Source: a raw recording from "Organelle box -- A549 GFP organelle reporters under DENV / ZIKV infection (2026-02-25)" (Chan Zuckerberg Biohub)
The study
Live A549 human lung adenocarcinoma cells, each well carrying one GFP-tagged organelle marker (EDC4, MAP1LC3B, NCLN, ATP1B3 or GOLGA2), were imaged in 3D every 6 h on a spinning-disk confocal, in two uninfected wells, one Dengue-infected well and one Zika-infected well per marker.

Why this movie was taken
It is one of 8 NCLN fields from the Zika well (D3), part of a systematic collection pairing organelle reporters with label-free phase; it was not chosen for what it shows. Comparison fields are Dengue (C3) and uninfected (A3, B3). Left panel: GFP-tagged NCLN, an endoplasmic reticulum marker, as a maximum projection that may not span the whole cell depth (gamma 0.7, fixed contrast, brightest parts can saturate). Right panel: label-free phase, one plane, same field. Only 4 frames, at 0, 6, 12 and 18 h after the first frame; filming began a few hours after virus was added, dose not given. 0.352 µm per pixel. No channel reports which cells are infected. Cells can move, divide or detach unseen between frames; bleaching, drift and focus are uncorrected. Fields of one well may overlap and are not independent replicates.

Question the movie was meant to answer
Do the distribution and brightness of the NCLN reporter, and the shape and number of cells, change over 18 h in a Zika-exposed well, and if so how?

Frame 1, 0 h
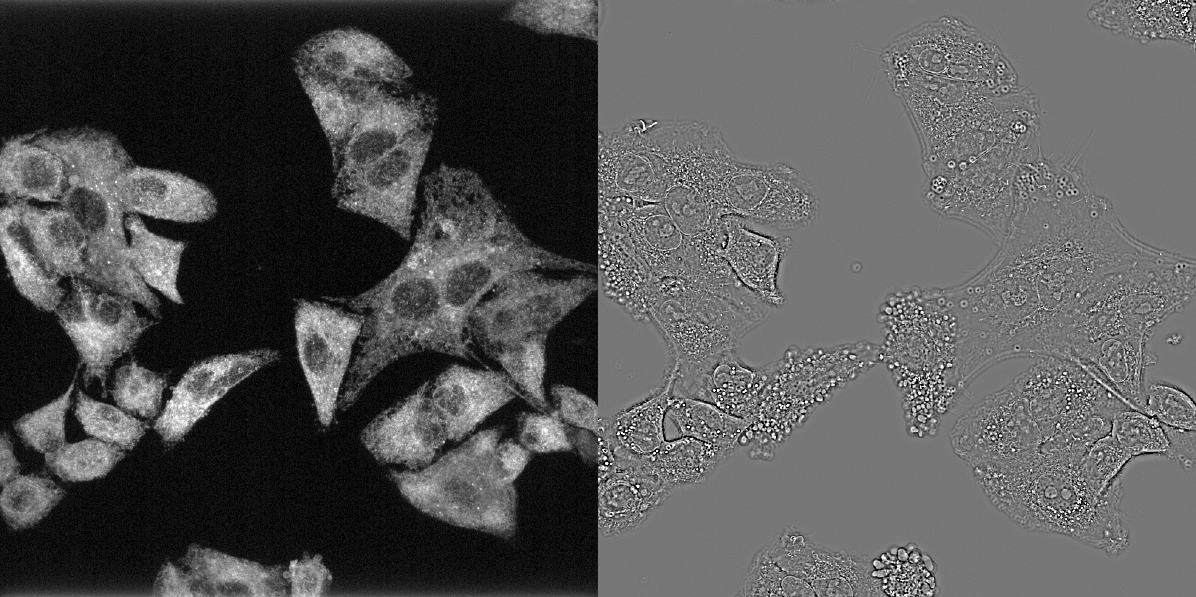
The NCLN reporter marks the endoplasmic reticulum (ER), the membrane network where A549 cells make secreted and membrane proteins. Nicalin is known from other work to sit in the ER membrane with NOMO and TMEM147, in a ribosome-bound translocon for multi-spanning proteins (PMC7505659). Zika depends on the same membrane: its polyprotein is inserted there, and in other studies the virus folds ER into replication vesicles, often gathered beside the nucleus (PMC10754076). The series asks whether such remodelling, or cell loss, becomes visible over 18 h.

For now most cells keep an extended ER. NCLN fills the cytoplasm, leaves the nuclei dark, and thins into a lacy network at the edges of the large spread cell, which appears to hold two nuclei. Small, compact cells look brighter, probably because their ER is stacked in a thicker body, though expression may also differ. One cell at the base of the left island is already an exception: its NCLN is massed beside two dark nuclei, about three times brighter than the typical level around it. That is too ordinary a position for ER, and too early, to be read as a replication site.

The cells form loose islands with free space between them. Phase shows a triangular and an elongated cell studded with round bodies, and a single rounded, blebbing cell at the field edge. All three still retain NCLN around a darker nucleus. Early infection, handling, incomplete spreading or ordinary cell death could each explain this, and uninfected wells hold similar studded cells at the start, so the blebs are no sign of infection.

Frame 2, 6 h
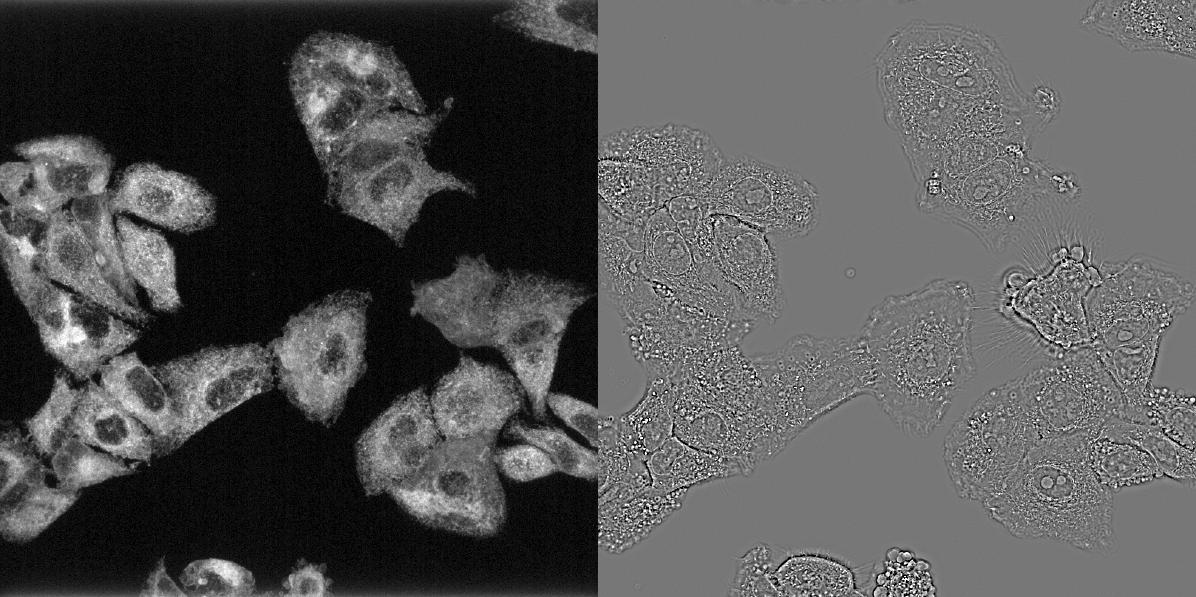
Some cells now gather their ER into compact masses. In two cells of the upper island NCLN forms bright patches beside dark nuclei, where at 0 h it was more even, and a lower-island cell gathers a bright band to one side of its nucleus. The left-island cell that already had a juxtanuclear mass keeps it, now sharper and brighter, so that cell changed in degree rather than kind. A bottom-edge cell shows a brilliant crescent, but phase shows it drawn up and thick-edged, so thickness may account for much of that brightness. Zika-driven ER remodelling, known from other studies, would fit the flat upper cells best, but ER stress or local thickening could look the same, and many neighbours keep a diffuse network.

The large, apparently binucleate cell has lost its broad, lacy spread. A small, thick-edged cell, probably the same one, now sits there with blebs at its margin and retraction fibres fanning over the vacated surface. Its NCLN is dim and even, with no dark nucleus, so compactness alone does not set brightness. Mitotic cells in an uninfected well look similarly dim and even and trail such fibres, so rounding for division is possible; its angular, blebbing outline also fits contraction through stress or migration.

The triangular and elongated cells have apparently shed or resorbed their blebs and flattened, so that blebbing was probably reversible. The rounded cell at the edge still blebs.

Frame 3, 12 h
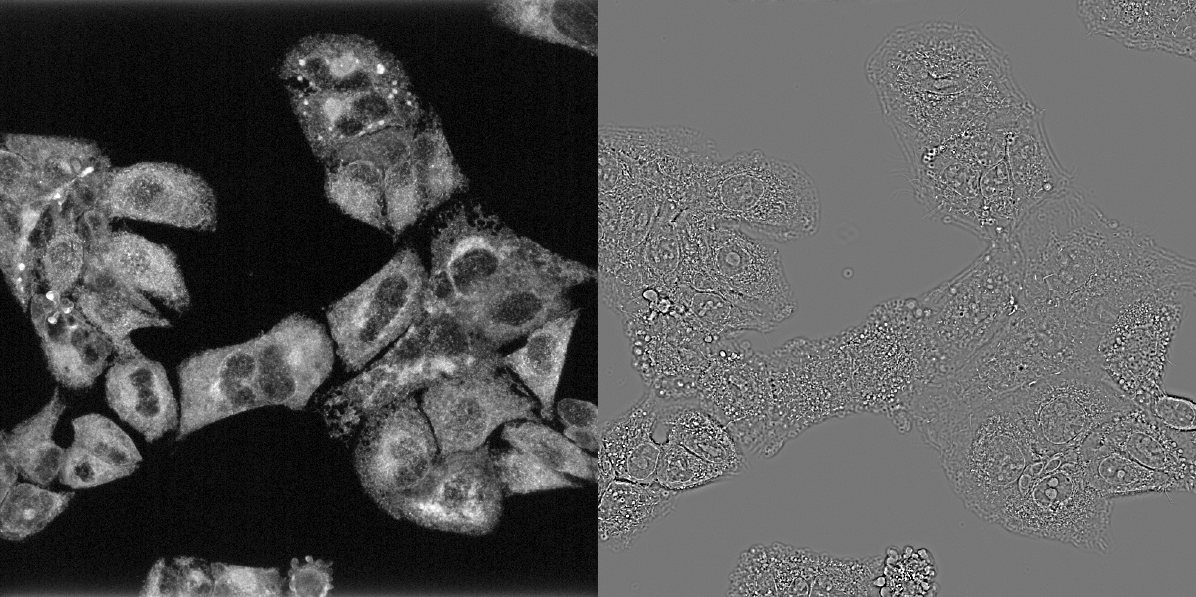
The contracted cell's collapse was apparently reversible. Thin, flat cells now occupy its place and the gap around it, with several dark nuclei and a lacy NCLN network at their margins, so ER has extended into the spreading cytoplasm. It may have divided and respread, or neighbours may have moved in; the event itself fell between frames.

One spread cell has a dense NCLN crescent against its nucleus and another a bright band. Dense central ER crescents are reported in Zika-infected cells (PMC7708840), but ordinary perinuclear ER after respreading could look the same. The lower-island cell keeps the band it had at 6 h, and phase now shows several oval outlines pressed against its nucleus, perhaps vacuoles.

In the upper island, the two juxtanuclear patches persist and become rounder, now with bright puncta scattered around them, more than at 6 h. In other work Zika starts several small ER clusters in the periphery that move inward and merge with a perinuclear one (PMC10754076), so these could be satellite replication clusters; reporter aggregates or lysosomal material would also fit.

The bright globules low in the left island are different: they coincide with refractile rounded bodies in phase, so they are probably ER-containing blebs or fragments of a damaged cell, next to the cell that held the sharp juxtanuclear mass. A bright streak higher in that island remains unexplained. Elsewhere most cells keep a diffuse ER and the field shows no net cell loss, while the rounded edge cell still blebs.

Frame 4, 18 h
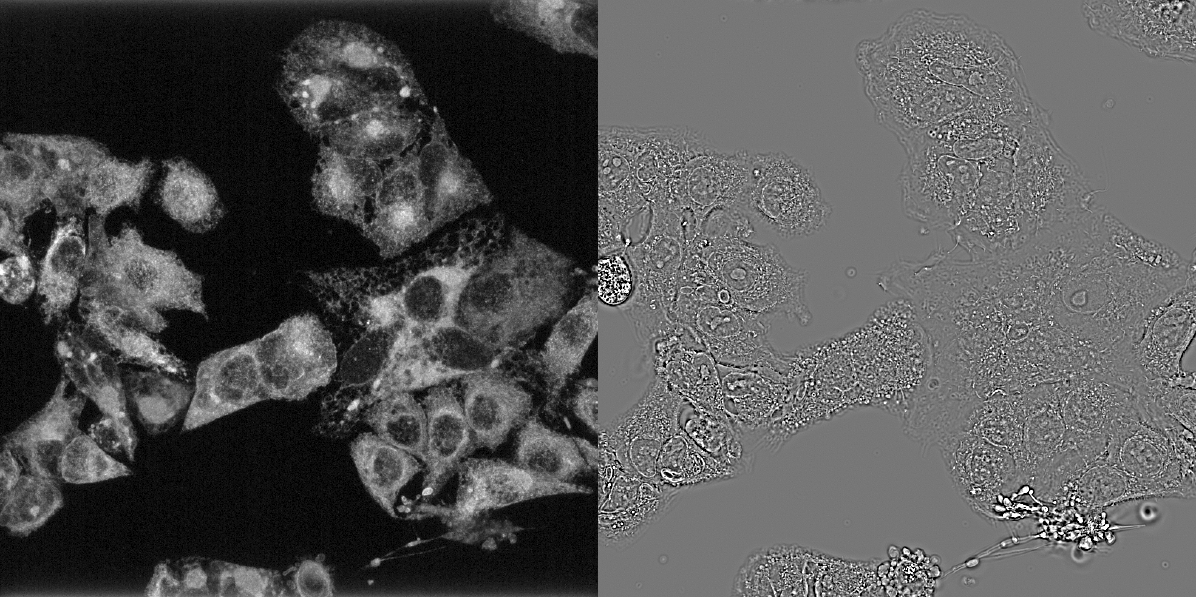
More cells now concentrate their ER into one compact body. In the upper island, two cells had clear NCLN patches at 12 h; now about six rounded patches lie near nuclei, each roughly 50 to 90 µm², while the surrounding network is dimmer. A cell beside the left island looks similar. Such persistence and spread across neighbours fit Zika gathering ER into perinuclear replication compartments, reported at 50 to 300 µm² in other cells (PMC10754076), better than transient thickening, though shared ER stress remains possible. The bright puncta there are fewer, perhaps cleared or drawn into the patches.

NCLN has also dimmed across the field: its typical level over the cells is about a quarter below that at 12 h, although the cells cover hardly more ground. Lower reporter synthesis, ER withdrawn into the compact bodies or thinner cells could each contribute; flaviviruses are known to repress host translation (PMC5225315).

The flat central cells have dense NCLN around sharply dark nuclei and an open, lacy periphery. Spreading alone could produce this, and the 12 h crescent has not persisted as a distinct structure.

Damage is now plain: at the lower edge of the lower island, a cell has broken into blebs trailing retraction fibres, with little NCLN left, probably apoptotic. It lies where the cell with the bright NCLN band sat at 6 and 12 h, so that cell has probably died. A rounded, granular cell with bright NCLN inclusions has appeared in the left island, where gaps have opened. Yet several small cells with intact nuclei fill the lower island, possibly after division. Nothing here reports whether the dying cells were infected.

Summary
NCLN marks the ER, where A549 cells insert membrane proteins and where Zika, from other work, builds its replication compartments. At 0 h most cells hold a diffuse ER, lacy at the edges of the large, apparently binucleate cell; one left-island cell already has a juxtanuclear mass. By 6 h two upper-island cells have gathered ER into bright patches beside dark nuclei and a lower-island cell into a band, while the large cell has probably contracted to a small body with retraction fibres, perhaps in mitosis. By 12 h flat cells fill that space, bright puncta surround the upper-island patches, and a left-island cell seems to shed ER-filled fragments. By 18 h most upper-island cells carry a compact NCLN body, the puncta are fewer, and NCLN has dimmed across the field. Perinuclear gathering by Zika is the likeliest reading of the compact bodies, though ER stress could do the same. Cells also bleb and recover early, so blebbing alone does not mean death. By 18 h the lower-island cell with the band has probably died, leaving blebs in its place, while intact small cells crowd that island.

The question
The movie answers this largely, for description. NCLN distribution changes: diffuse ER becomes focal patches in some cells at 6 h, persisting at 12 h and involving most of the upper island at 18 h. Many cells never show this. Brightness rises locally where ER compacts, but the typical level over cells holds until 12 h and ends about 25% below the start. Shape changes repeatedly through spreading, contraction and blebbing. Cells show no net collapse: covered area rises from about 46 to 53% of the field, with clear death at 18 h.

Comparison fields support a difference between wells. Compact bodies (NCLN at least 1.8 times its local mean) grow from about 1 to 3% of cell area here and from 1 to 2% up to 4 to 5% in two other Zika fields, but only from 1 to 2% up to 1.5 to 2% in three uninfected fields. Typical NCLN falls 17 to 28% in the Zika fields, with no such fall in the uninfected ones, where covered area grows about 1.5-fold. This ties compaction, dimming and slower growth to the Zika-exposed well, but it is one well, thickness affects brightness, and without an infection marker no single cell's change can be assigned to the virus.

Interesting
1. In the upper island ER compaction appears first in two cells, then in their neighbours. This could be local viral spread, asynchronous first-round infection or shared stress. Confidence is good for the sequence, moderate for a link to Zika exposure, low for how it spread. Stain NS3 or double-stranded RNA after imaging, and block secondary spread with neutralising antibody.

2. NCLN puncta surround compact-ER cells at 12 h and are fewer at 18 h. They could be small peripheral replication clusters converging on the main one, as filmed in Zika-infected HeLa cells (PMC10754076), ER fragments bound for lysosomes, or reporter aggregates. The change is fairly clear, its meaning uncertain. Image LAMP1 and LC3 with NCLN every few minutes, then stain double-stranded RNA.

3. NCLN dims over the last 6 h in all three Zika fields examined. Host translation repression, reported for Zika (PMC5225315), could starve the reporter of new protein; loss of ER or thinner cells are alternatives. Confidence is good for the fall, low for the cause. Measure whole-cell volume NCLN beside a second ER marker and a puromycin pulse.

